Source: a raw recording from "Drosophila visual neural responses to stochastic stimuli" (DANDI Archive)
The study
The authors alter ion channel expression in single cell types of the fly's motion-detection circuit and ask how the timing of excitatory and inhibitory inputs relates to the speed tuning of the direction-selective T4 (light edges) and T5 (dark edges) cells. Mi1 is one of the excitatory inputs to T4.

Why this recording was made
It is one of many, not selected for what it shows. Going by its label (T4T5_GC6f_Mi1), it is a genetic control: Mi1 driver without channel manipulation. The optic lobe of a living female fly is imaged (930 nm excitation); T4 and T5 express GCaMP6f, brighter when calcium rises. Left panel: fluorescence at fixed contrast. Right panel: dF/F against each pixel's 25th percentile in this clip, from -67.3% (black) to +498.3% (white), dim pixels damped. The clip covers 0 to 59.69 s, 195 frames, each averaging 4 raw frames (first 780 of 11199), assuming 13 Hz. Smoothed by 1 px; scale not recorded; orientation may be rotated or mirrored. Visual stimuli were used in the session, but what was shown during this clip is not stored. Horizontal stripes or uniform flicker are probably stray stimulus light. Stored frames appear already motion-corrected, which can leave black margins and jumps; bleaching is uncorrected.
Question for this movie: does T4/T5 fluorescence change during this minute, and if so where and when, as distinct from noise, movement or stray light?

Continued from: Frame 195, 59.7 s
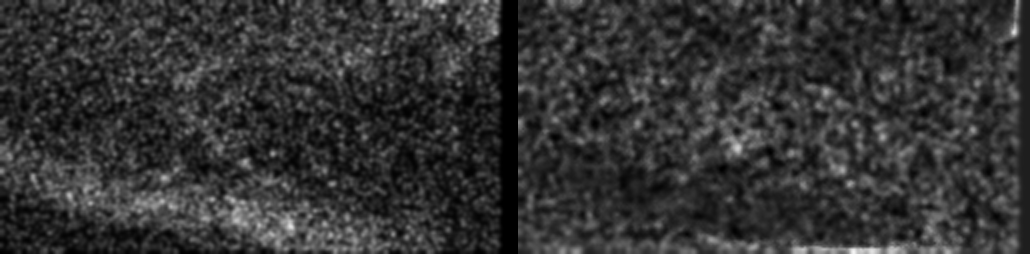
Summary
T4 and T5 dendrites compare excitation, including Mi1 input to T4, with inhibition from neighbouring columns. T4 responds to light edges and T5 to dark edges, and both send axons to the lobula plate (PMC5582866). Here a dense oblique band, probably T4 dendrites in medulla layer 10, is separated by a gap with crossing fibres from fainter processes, probably lobula plate terminals. A uniform background, probably stray display light, rises from 9.2 s, holds from about 14 to 21 s, is gone by 26.5 s, and repeats from 32.6 to 49.8 s and again from 57.2 s. As it rises, calcium waves cross the band with lit neurites and terminals: at 11.7 to 12.9 s toward the band's upper end, and at 33.5 to 35.1 s the opposite way. As it falls, near 24 and 46.5 s, the terminals respond while most of the band stays at rest. Terminals were also active at 0.6 s and 13.5 to 14.2 s. In steady light or darkness the cells are quiet.

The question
Yes. The strongest changes are two waves along the band, in which local fluorescence doubles or nearly triples, with the terminal region about doubling across the gap. Terminal responses of about 75% and 55% come near 24 and 46.5 s, and a terminal patch nearly doubles at 0.6 s. Each lasts about a second or two. The image jumps by a few pixels during several of them, together with its margin, which suggests registration; shifts of that size cannot produce these increases. Depth movement cannot be excluded from one plane, but other flies of this genotype respond at similar times in their recordings, so stimulus drive is much likelier. The slow dF/F rises are stray light: they add similar absolute amounts to labelled and unlabelled areas, so the bright band only looks dark. Border strips are registration artefacts. What was shown remains unknown.

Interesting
1. The waves along the band at 12 and 34 s ran in opposite directions. Neighbouring T4 columns may have been driven in turn by light edges moving opposite ways. I am fairly confident of the reversal, less so of the cause. Stimulus timestamps, and whether wave direction follows edge direction in the remaining recording, would test it.

2. Rising light engaged both band and terminals, whereas falling light engaged mainly terminals. This would separate T4 from T5 if the band is medulla layer 10. Confidence is moderate, because the band's far end also brightened slightly near 24 and 46.5 s, close to the border. T4-only and T5-only labelling with the same stimuli would decide.

3. A compact, roughly ring-like profile sharpened across the gap at 30.5 to 32.9 s without a calcium rise. It could be a T4/T5 soma with indicator excluded from the nucleus, or a gap among neurites. Confidence is low. A z-stack with a nuclear marker would decide.

